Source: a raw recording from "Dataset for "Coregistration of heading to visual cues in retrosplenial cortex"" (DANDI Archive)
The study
The authors image calcium activity in posterior dysgranular retrosplenial cortex of awake head-fixed mice inside a round, air-floated chamber with visual cues on its wall. They ask how this cortex aligns the sense of heading with visual landmarks. Across the collection, either local excitatory neurons or incoming axons are imaged.

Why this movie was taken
It is one of many recordings and was not chosen for what it shows. A motor turns wall and floor around female mouse SKKS126 (first rotation block, lit according to the protocol). Excitatory neurons express GCaMP6s (Slc17a7-Cre transgenic); brightening reports calcium rises from firing. One two-photon fluorescence panel, 1.63 µm per pixel, about 780 µm across. It covers 0 to 59.6 s in 150 frames, about 0.4 s apart, each averaging 4 raw frames (raw 1-600 of 15050). Timing assumes 10 raw frames/s as in the paper; the file states about 20. Heading starts at 229 degrees; full turns are completed at 17.2, 34.2 and 51.9 s. Cue positions are not recorded. Sideways motion was corrected, but focus shifts remain; bleaching is uncorrected. Contrast is fixed, smoothing is light, and the picture may be rotated or mirrored. Averaging blurs brief events, and three turns allow only limited comparison.

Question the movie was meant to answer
Does the activity of individual neurons vary with the mouse's heading relative to the chamber, and if so, how?

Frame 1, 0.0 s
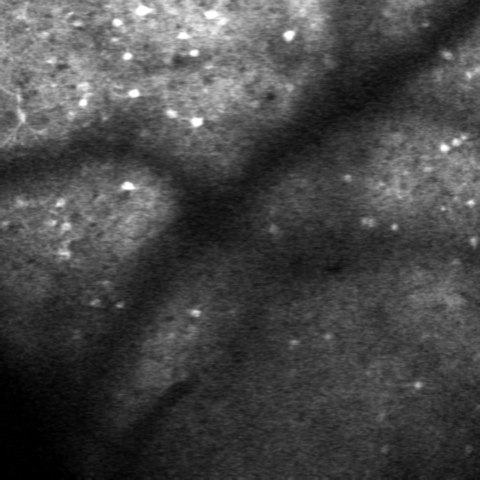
Excitatory neurons of the dysgranular retrosplenial cortex lie here in a mesh of their own dendrites and axons, the neuropil, beneath branching surface vessels whose blood absorbs light and shadows the tissue below. In other work, retrosplenial cortex receives heading signals from the anterior thalamus, and some of its cells fire mainly when the animal faces a particular direction (PMC10932540). Firing opens voltage-gated calcium channels, and GCaMP6s brightens as it binds the incoming calcium, then loses half its signal over roughly 0.4 to 2 s depending on expression (PMC4177405), so each signal trails its spikes. The motor turns the walls around a fixed head, changing heading relative to the cues without normal self-driven turning; a heading-tuned cell should brighten once per turn, at the same angle.

At 229 degrees, a scattered minority of cell bodies, roughly 10–20 µm wide, stand well above the neuropil, most of them in the tissue above the large vessel fork. One cell beside the left vessel branch also shows its dendrites. Small dark gaps in the neuropil are probably unlabelled or quiet cells, or capillaries. A single frame cannot separate firing from high resting calcium or strong indicator expression, and uneven brightness between regions partly reflects vessel shadow, so tuning remains untested.

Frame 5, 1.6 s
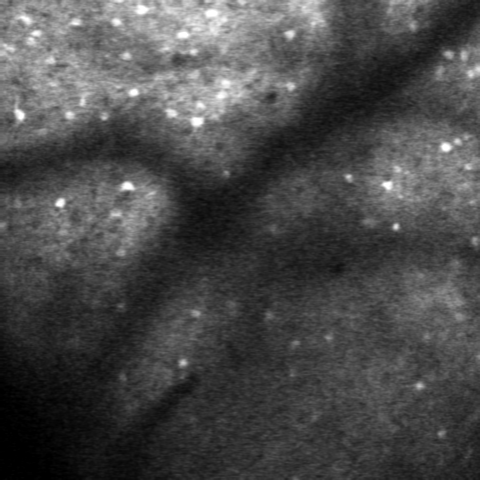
The brain has probably moved a few micrometres in depth under the objective, perhaps as the mouse braced or shifted during the rotation, so a slightly different plane of neurons is now sampled. The cell beside the left vessel branch loses its fine dendrites and becomes a compact soma, mostly between 0.8 and 1.2 s, while a cluster below that vessel vanishes and other somata appear across the field. Calcium decay alone would not so neatly exchange one set of cells and processes for another, so most of these changes cannot be read as firing starting or stopping.

A soma in the bright tissue on the far side of the vessel fork is a better candidate for a calcium rise: it appears within 0.4 s at 1.2 s and is brighter still at 1.6 s, although residual drift could contribute. The bright soma just below the left branch stays steady throughout. With only about a tenth of a turn completed, none of this tests heading tuning.

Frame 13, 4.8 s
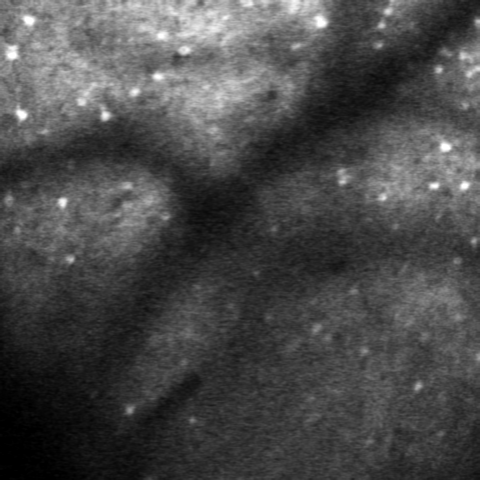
The cortex is moving back and forth in depth, so the focus alternates between at least two sets of neurons. The bright soma just below the left vessel branch loses more than half its signal by 2.8 s, is fully back at 3.2 and 3.6 s, and is nearly lost again at 4.4 and 4.8 s; the group beside the vessel fork goes with it, while other somata replace them. Calcium could hardly fall and recover so evenly across these cells, and the texture of the unlabelled tissue changes and returns in the same frames while the vessel shadows stay put, pointing to axial motion, perhaps from running or bracing.

Calcium may still be rising in individual cells. One soma above the left branch is brighter at 3.2–3.6 s than at 2.0 s, when a similar depth was in view. Another, near the edge beyond the fork, climbs from faint at 2.0 s to bright by 3.2 s and stays bright at both depths, as does a neighbour about 45 µm away that lights up between 3.2 and 4.0 s. These two are the stronger candidates. Just over a quarter-turn is complete, so heading tuning remains untested.

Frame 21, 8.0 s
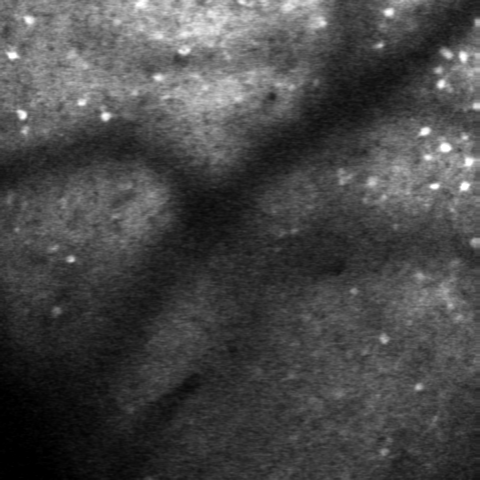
Several neurons beyond the right arm of the vessel fork probably begin to fire here, one after another, while the cortex only slides slowly in depth. Their somata light up at different times, the first between 5.2 and 6.0 s and another over 6.0–6.8 s, and most persist to 8.0 s. The texture of the unlabelled tissue changes little after 4.4 s, so one sudden change of focus does not explain them, though slow drift could contribute and a soma on the upper side of the left branch fades meanwhile.

The clearest rise is in the bright tissue beyond the fork: an elongated soma absent at 4.8 s emerges by 5.6–6.0 s and climbs over about 2 s to full brightness, while a bright neighbour about 40 µm away stays within a tenth of its level. That pace suits calcium building up during a sustained bout. The soma still bright below the left branch at 4.8 s fades over about 2 s, as calcium clearance or drift would allow. A soma just above that branch brightens by about half again between 6.0 and 6.8 s and is only slightly weaker at 8.0 s. Not quite half a turn is complete, so none of these events yet shows heading tuning.

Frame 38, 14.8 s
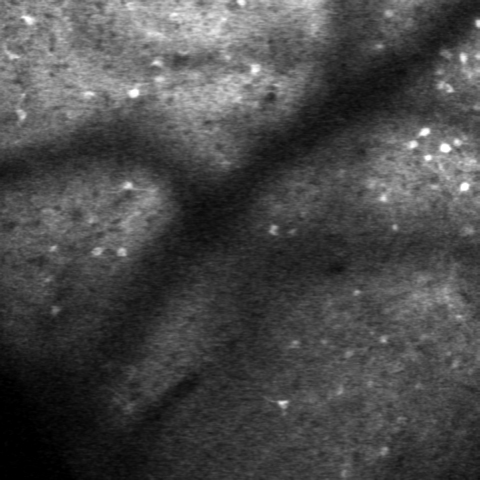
A neuron beyond the vessel fork probably fires through part of this interval. Its soma, absent before, appears within 0.4 s at 8.8 s beside the largest bright soma, holds at a moderate level to 12.4 s, about 185–265 degrees into the turn, and is gone by 13.6 s, while the large soma and another neighbour about 15 µm away stay lit. Some 90 µm away, another soma brightens by 9.2 s and persists to 13.6 s. A bright trio there, including the elongated cell that lit up around 6–7 s, persists throughout, suggesting sustained firing, high resting calcium or strong expression, not a brief heading-locked response.

The cortex meanwhile drifts in depth, then jumps part of the way back toward its starting level between 13.6 and 14.8 s. Several somata above the left vessel branch fade together by about 11 s. At the jump, the cell beside that branch regains some of its dendrites, two somata reappear below it, and a triangular soma with a process comes into view in the lower tissue. One soma above the branch brightens at 11.2–12.4 s while most neighbours stay dim, so it may have fired too, though an intermediate depth could expose it. The turn is about 310 degrees along, so no heading has yet repeated.

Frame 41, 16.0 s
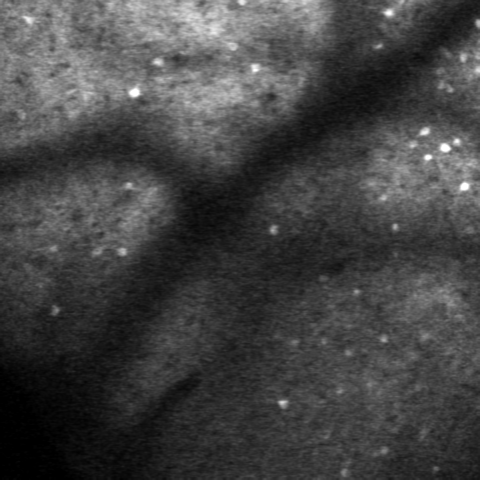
The cortex is now fairly steady in depth, and one neuron on the upper side of the right vessel arm, near the edge of the field, probably fires. Its soma doubles in brightness from 14.8 to 16.0 s in steady steps, a pace that suits calcium accumulating, while the texture of the unlabelled tissue barely changes. A nearby soma brightens slightly too, so a small change of focus could still contribute.

A slight residual slide probably remains, because the thinnest structures go first. The cell beside the left vessel branch loses most of its visible dendrites by 15.2 s and shrinks to a faint soma by 15.6 s, and the triangular soma in the lower tissue loses its fine process while its cell body stays bright. One of the paired somata below the branch fades while the other holds; calcium clearance could explain that cell. The bright soma above the left branch holds nearly steady. The turn is about 335 degrees along, so tuning is still untested.

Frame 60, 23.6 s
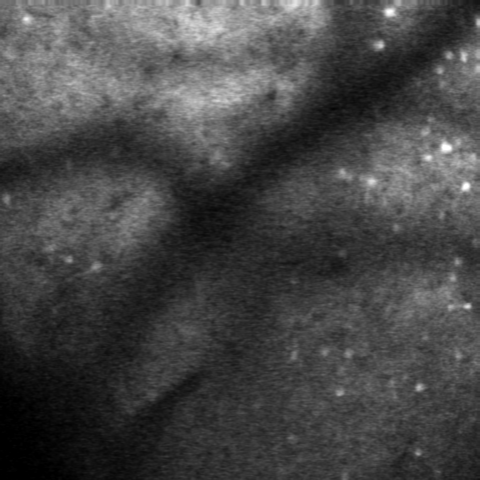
The cortex is still moving in depth as the first turn closes and the second begins, with an excursion at 16.8–18.0 s and a lasting jump at 20.0 s. By 17.2 s the bright soma above the left vessel branch and the pair below it fade together; by 18.4 s the pair and, more dimly, that soma are back, then all are lost again by 20.0 s. At 17.2 s heading matches the start, yet the cell with dendrites beside the branch is missing, probably because the focus differs.

After the jump a depth like that of 5–9 s is in view, and cells seen then return. A soma lower on the left side brightens from 20.8 to 22.0 s, then loses over half its signal by 23.6 s, as calcium entry and clearance would allow; it was also bright at about 4.8–9 s, roughly 100–190 degrees into the first turn against 60–140 now. Two somata beyond the fork emerge by 22.4 s with a cell bearing a thin process, and both were also faintly or clearly lit in the first turn at this depth. Heading tuning would fit these overlaps, but so would a depth that happened to return. Two bright somata beyond the fork persist regardless of depth, showing no obvious heading dependence.

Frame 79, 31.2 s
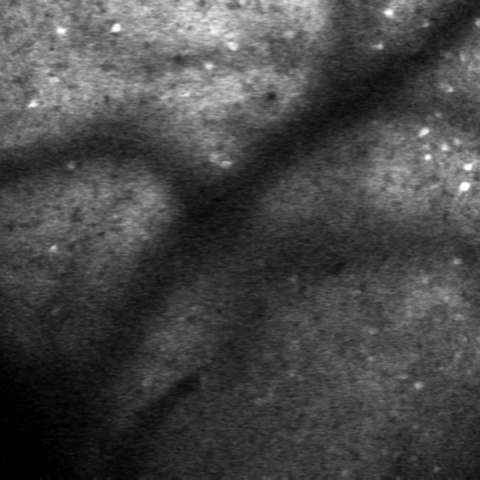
A neuron beyond the vessel fork probably fires a bout here, giving one of the clearest calcium signals so far, and it is the cell that was lit at 8.8–12.4 s. It brightens by 24.8 s, is strongest at 27.2–28.0 s, is faint at 28.8 s and gone by 29.2 s, while the soma just below it, some 15 µm away, changes much less. The unlabelled tissue looks nearly the same at 28 and at 30–31 s, when this cell is absent, so its loss is unlikely to be focus alone. Its bouts cover about 185–265 degrees of the first turn and 165–250 of this one. That overlap is what a heading-tuned cell would show, but two turns cannot exclude coincidence, and the first bout was about half as bright.

The elongated soma just above this group, bright through most of the first turn, fades slowly to almost nothing by 28.4 s and is bright again by 29.6–31.2 s. The cortex jumps in depth at 29.2 s, but its plane at 30–31 s again resembles that of 26–28 s, so renewed firing is likely. Its long first bout argues against one narrow preferred heading.

Several somata above the left branch also emerge together by 27.2–28.8 s while others fade, so depth still shifts. One of the two somata called persistent earlier dims by 31.2 s.

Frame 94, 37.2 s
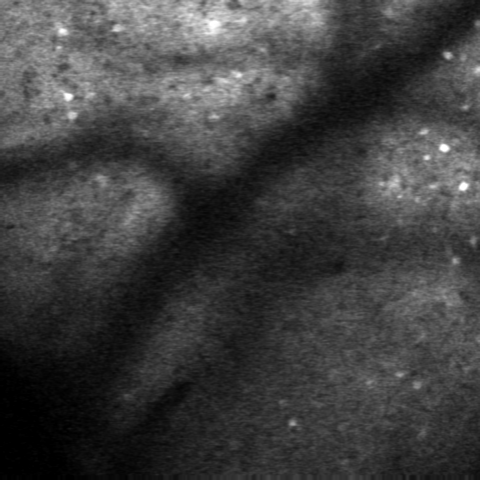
Three neurons beyond the vessel fork change their firing independently as the second turn ends, while the plane there stays nearly constant. The large soma that had been bright almost continuously dims from 30.8 s to about 40% of its level at 33.2 s, then returns to full brightness within 0.4–0.8 s. Four close neighbours, including the elongated soma some 40 µm away and the one nearest the edge, do not dip with it. A pause in sustained firing followed by renewed firing fits this fall and rapid rise better than focus does. Between these cells, another soma appears within 0.4 s at 32.0 s and halves over about 2 s, as calcium clearance would.

The elongated soma stays bright to about 35.2 s and is at roughly half its level by 37.2 s, so it and the large soma are bright together for some 2 s and do not simply take turns. The large soma did not dip at this phase of the first turn, when the cells were also in view, so its pause is not yet tied to heading.

A soma just below the left branch brightens between 32.0 and 33.2 s and is gone by 37.2 s. Two somata appear together above that branch as a lower one fades after 36.0 s, so the cortex probably begins another slide in depth. The third turn is about 45 degrees along.

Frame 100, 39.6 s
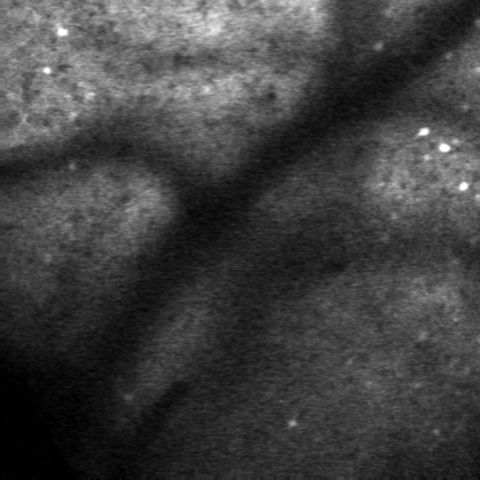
A neuron beyond the vessel fork probably fires more strongly here. The elongated soma, at about half its usual brightness at 37.2 s, climbs within a second to its highest level yet by 38.4–38.8 s and stays there, while the soma some 40 µm away and the one nearest the edge hold steady. The same cell was bright from 29.6 to 35.2 s, about 265 to 15 degrees, and through most of the first turn from about 7 s onward, so it does not have one narrow preferred heading. Because it and its neighbours are now bright together, a simple depth swap between them is less likely.

The cortex is meanwhile sliding gradually in depth. Above the left branch, the two recently exposed somata fade as another, higher up, brightens by 38.4 s, and fine processes come into view by 39.6 s. Two somata in the tissue below the right arm also fade. That slow exchange could contribute to the neuron's rise too.

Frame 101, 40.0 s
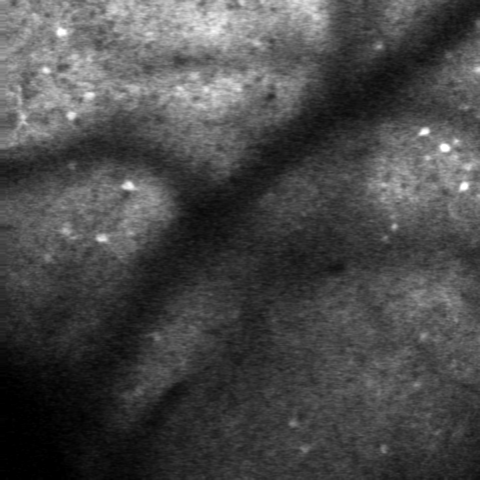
Neurons across the field brighten within 0.4 s, and the neuropil between them brightens by about a tenth as well, so a shared rise in firing is possible alongside the continuing slide in depth. Below the left vessel branch, two bright somata and a fainter one appear at once. Above it, two somata sharpen and a cell near the edge, whose processes were already emerging, shows its soma and dendrites. A brighter neighbour dims by only a quarter, which GCaMP6s could do by itself. The texture of the unlabelled tissue changes no more than in the frames just before, so a sudden jump of the focal plane is not clearly shown. The vessel shadow brightens too, however, so part of the change may be optical.

The dendrite-bearing cell is probably the one seen at the start and at 14.8 s. It returns about 105 degrees into the turn, against about 315 degrees at 14.8 s, so the depth that shows it is not tied to one heading.

Beyond the fork, the three bright neurons hold nearly steady, including the one that brightened by 38.4 s. Its rise is therefore somewhat more likely to be firing, though it may simply be less depth-sensitive there.

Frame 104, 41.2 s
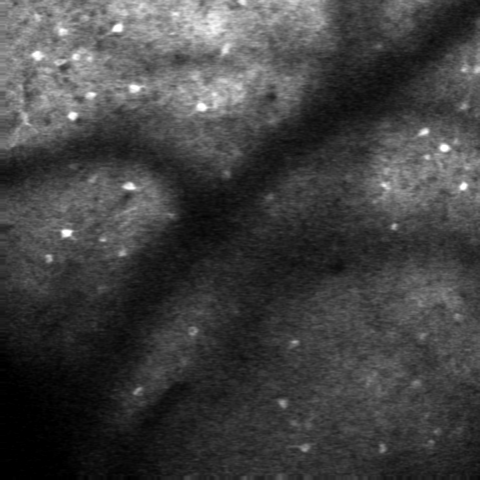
More neurons come into view in stages over about 1.2 s, through a slow slide in depth, continuing firing, or both. By 40.4 s a soma with short processes appears above the left vessel branch, along with others near the edge and in the tissue strip below the fork; by 40.8–41.2 s more follow nearer the fork and in the lower tissue. The neuropil peaks at 40.0–40.4 s and then dims, so it does not follow the later somata. Other somata fade at the same time, which argues against a simple field-wide burst.

Two somata in the strip look like rings, probably because the focal plane cuts through nuclei, from which GCaMP6s is usually largely excluded.

Below the left branch, one soma brightens steadily while another, about 60 µm away, fades. The first may be firing, but a tilted slide could explain both. Beyond the fork, one of the three bright neurons shrinks and shows a process, so its signal also depends on depth. Near 130 degrees into the turn, heading tuning remains unresolved.

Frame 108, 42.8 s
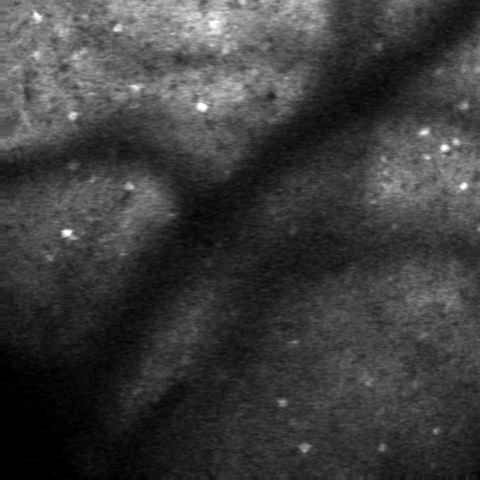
Many of the neurons exposed around 40 s fade again, either because the cortex keeps sliding slowly in depth or because calcium is clearing after shared activity. Above the left vessel branch several somata fade over 1.6 s, and the cell near the edge loses its soma and most of its dendrites; the ring-shaped somata in the strip below the fork disappear too. The neuropil dims by about a tenth over the same time, as a fading burst would produce. Other somata appear by 42.4 s, including one near the far corner above that branch, and fine dendrites are lost, so some exchange of depth is also likely.

Below the branch, the soma nearer the vessel dims steadily, while the other bright one holds and a small process or second cell emerges beside it. Beyond the fork, a soma about 20 µm from one of the three bright neurons is bright again by 42.0–42.4 s; it may be firing, but that neighbour dims slightly, so drift could explain both. About 165 degrees into the turn, neither change establishes tuning.

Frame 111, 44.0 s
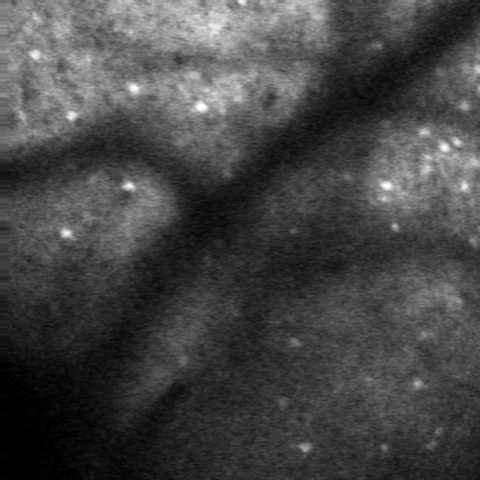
The cortex is probably moving in depth again, slowly at first and then with a quicker step between 43.6 and 44.0 s. Above the left vessel branch, two somata near the far edge fade by 43.6 s while two others nearer the branch brighten. In the lower tissue, one soma appears as two fade. Calcium entry could explain each gain, but not this coordinated exchange.

Below the branch, the soma nearer the vessel recovers steadily from 43.2 s while the other dims and loses its side process. Renewed firing is possible, but this reversal makes the earlier dimming less convincing as calcium clearance.

Beyond the fork, a soma jumps to bright at 44.0 s, with a fainter one just below, as the soma nearest the edge dims; that cell's steadiness therefore also depends on depth. The newly bright soma sits about 90 µm from the neuron that fired near this heading last turn, so it is a different cell. At its own position a soma was lit at 1.2–4.0 s, about 25–85 degrees into the first turn, not near the present 190 degrees, so one fixed preferred heading does not fit.

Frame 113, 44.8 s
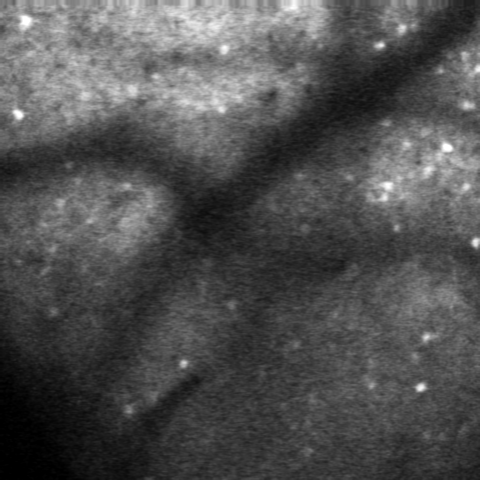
The cortex has probably jumped in depth, mostly between 44.0 and 44.4 s in the largest step of the movie so far, with residual drift to 44.8 s. Below the left vessel branch, the soma farther from the vessel loses about 85% of its signal within 0.4 s, too fast for GCaMP6s to decay, and the nearer one almost disappears by 44.8 s. Somata above the branch fade while one near its far end and then another toward the corner emerge; others appear beside the right arm and in the strip below the fork. A dark streak in that strip, probably a small vessel, also lengthens and sharpens, which neural calcium cannot explain. The neuropil brightens by roughly a fifth from 43.6 s, but so does the vessel shadow, so depth or stray light could account for it as well as shared firing.

Beyond the fork, the soma that turned bright at 44.0 s keeps about nine-tenths of its brightness through the jump, while its neighbour just below strengthens and then weakens. Its rise may therefore be partly firing, although it could span both depths. Another bright soma holds while two neighbours fade. Near 205 degrees into the turn, no brightening can be assigned to heading.

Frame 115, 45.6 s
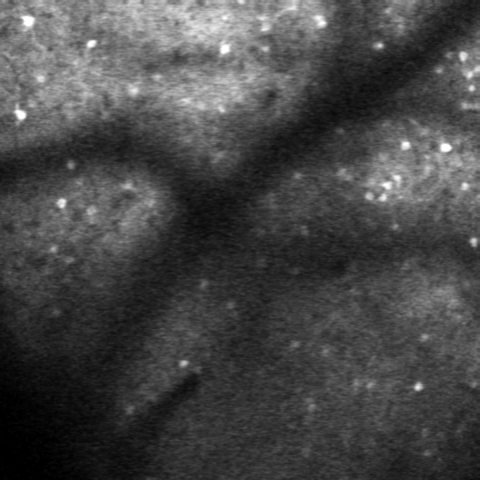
The cortex is probably still moving in depth, bringing a plane with more somata into focus over about 0.8 s. Beyond the fork, a blurred cluster separates into four compact cell bodies, and more somata emerge near the edge past the right arm. Above the left vessel branch, one soma appears faintly by 45.2 s and is bright by 45.6 s, another emerges near the right arm, and fine processes sharpen. A soma above the right arm fades by 45.2 s and another in the lower tissue dims, so cells are again exchanged and not simply activated together.

Below the left branch, a soma faint at 44.8 s becomes bright and a dimmer neighbour follows. Its position matches the cell that was bright there in the first seconds, not the two somata lost at 44.4–44.8 s, so a different plane has returned.

Beyond the fork, a soma about 60 µm from a steady bright one appears at 44.8 s and doubles by 45.6 s. It was absent at these headings in both earlier turns. GCaMP6s could rise this way during firing, but the nearby sharpening weakens that reading. At about 225 degrees into the turn, heading tuning remains unproven.

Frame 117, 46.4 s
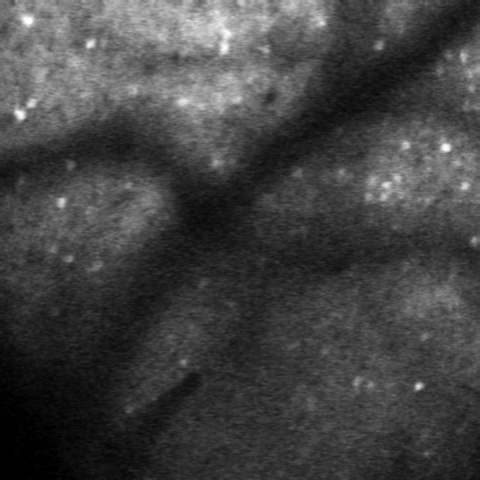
The cortex is probably still sliding in depth, passing beyond the plane that came into focus at 45.6 s. Beyond the fork, the four compact somata blur together again and the cells past the right arm fade, undoing the sharpening just described, while the bright soma in the strip below the fork also dims. Above the left branch, two somata fade mostly by 46.0 s as another emerges about 25 µm from a bright cell that stays in view. Below the branch, one soma fades as two lower ones appear in turn. Calcium clearance could dim individual cells, but not account for this exchange.

A soma at the tip of tissue between the vessel arms brightens over the whole 0.8 s, and another above the left branch brightens mainly after 46.0 s. GCaMP6s could rise this way during firing, but both were faintly visible at 45.6 s, so a change of focus may explain them. About 250 degrees into the turn, neither response establishes heading tuning.

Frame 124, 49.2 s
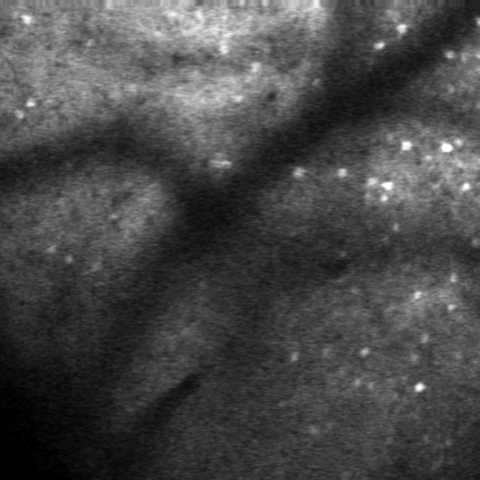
A neuron beyond the vessel fork probably fires here. The soma that first appeared at 44.8 s dims to about half by 47.2 s, is bright by 48.0 s and stays so, while the brightest neighbour about 60 µm away holds. One cell in the nearby cluster brightens alongside it, so drift remains possible. It is not the cell that brightened near 270 degrees last turn, which lies about 35 µm away, and nothing was lit at its own position at this heading in either earlier turn, even though a broadly similar depth was in view in the first. One fixed preferred heading therefore does not fit it.

The cortex is meanwhile still sliding in depth, exchanging one set of neurons for another over about 2 s. Below the left vessel branch, the bright soma fades through 47.2 s and is largely gone by 48.0–48.4 s; several somata above that branch dim, as does the one in the strip below the fork. Two somata just beyond the fork sharpen steadily, and others emerge above the right arm and in the lower tissue. Calcium clearance could explain individual losses, but not this shared exchange. In the lower tissue, another soma appears at 48.4 s and strengthens by 48.8 s, which suits calcium entry, though neighbours emerge too.

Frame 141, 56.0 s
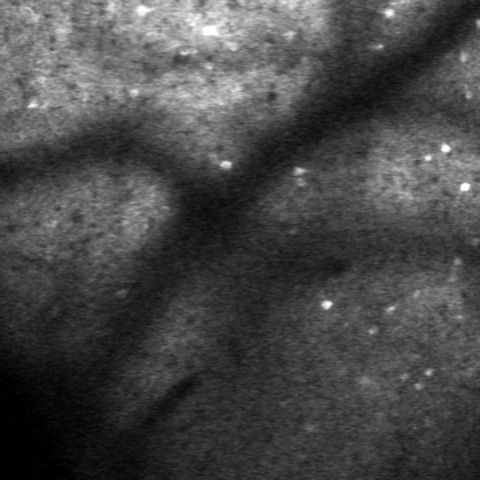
Several neurons probably end or begin firing bouts as the third turn closes and the fourth begins. Beyond the fork, most of the tight cluster fades between 50.0 and 51.6 s, with one cell halving in about a second. The soma that brightened at 48.0 s fades later, from about 51.6 s to nothing by 54.4 s, and it does not drop when the cortex steps sharply in depth at 52.4 s. Its smooth decline suits calcium clearance, and the separate timing argues that it and the cluster were not lost to one change of focus. One cluster cell lights up within 0.4 s at 50.0 s for about 1.5 s, near 320 degrees; it also flashed at 32.0 s, near 315 degrees of the previous turn, but was silent there in the first turn and also lit at 45.2 s near 215 degrees.

On the upper side of the right arm, a soma appears by 51.6 s, stays bright across the 52.4 s step and fades by 56.0 s, so calcium entry and clearance are likely.

The step at 52.4 s brings back a plane like that of 14.8 s. A soma with a short process sharpens near the fork, but it lies hundreds of micrometres from the triangular cell seen then. Beyond the fork, a small soma about 30 µm from a steady neighbour brightens at 52.4 s; that neighbour, not this cell, was the one that brightened at 34 s, so the two events are not one cell repeating.

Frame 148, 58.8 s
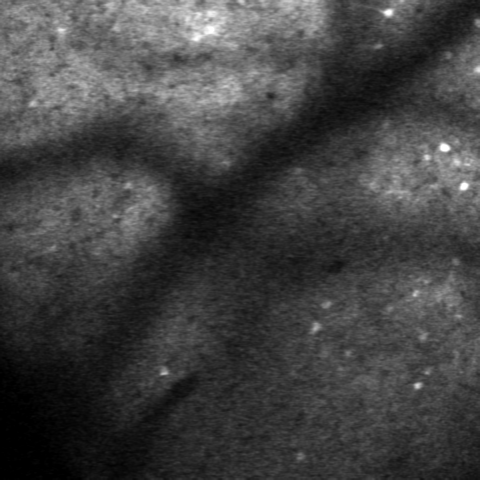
The cortex has probably stepped in depth again between 56.8 and 57.6 s, then drifted more slowly. The soma at the tip of tissue between the vessel arms, the pair just beyond the fork and the brightest soma in the lower tissue all hold until 56.8 s, then dim sharply together. Another soma emerges about 40 µm from the last of these and is clear by 58.0 s. Calcium clearance could dim one cell, but not this exchange.

Two somata beyond the fork persist through it. In the lower tissue, a soma is bright from about 57.2 s; it may be firing, but it comes up with the step and weakens again by 58.0 s, so drift remains possible. A soma in the strip below the fork appears at 58.4 s, near 140 degrees. Cells also appeared there around 105–130 degrees last turn, but at a different depth, so this is not a matched repeat. The depth steps themselves have come at many different headings, with the strongest ones near 60–90, 200, 255 and 10 degrees, so they show no sign of being locked to one part of the turn.

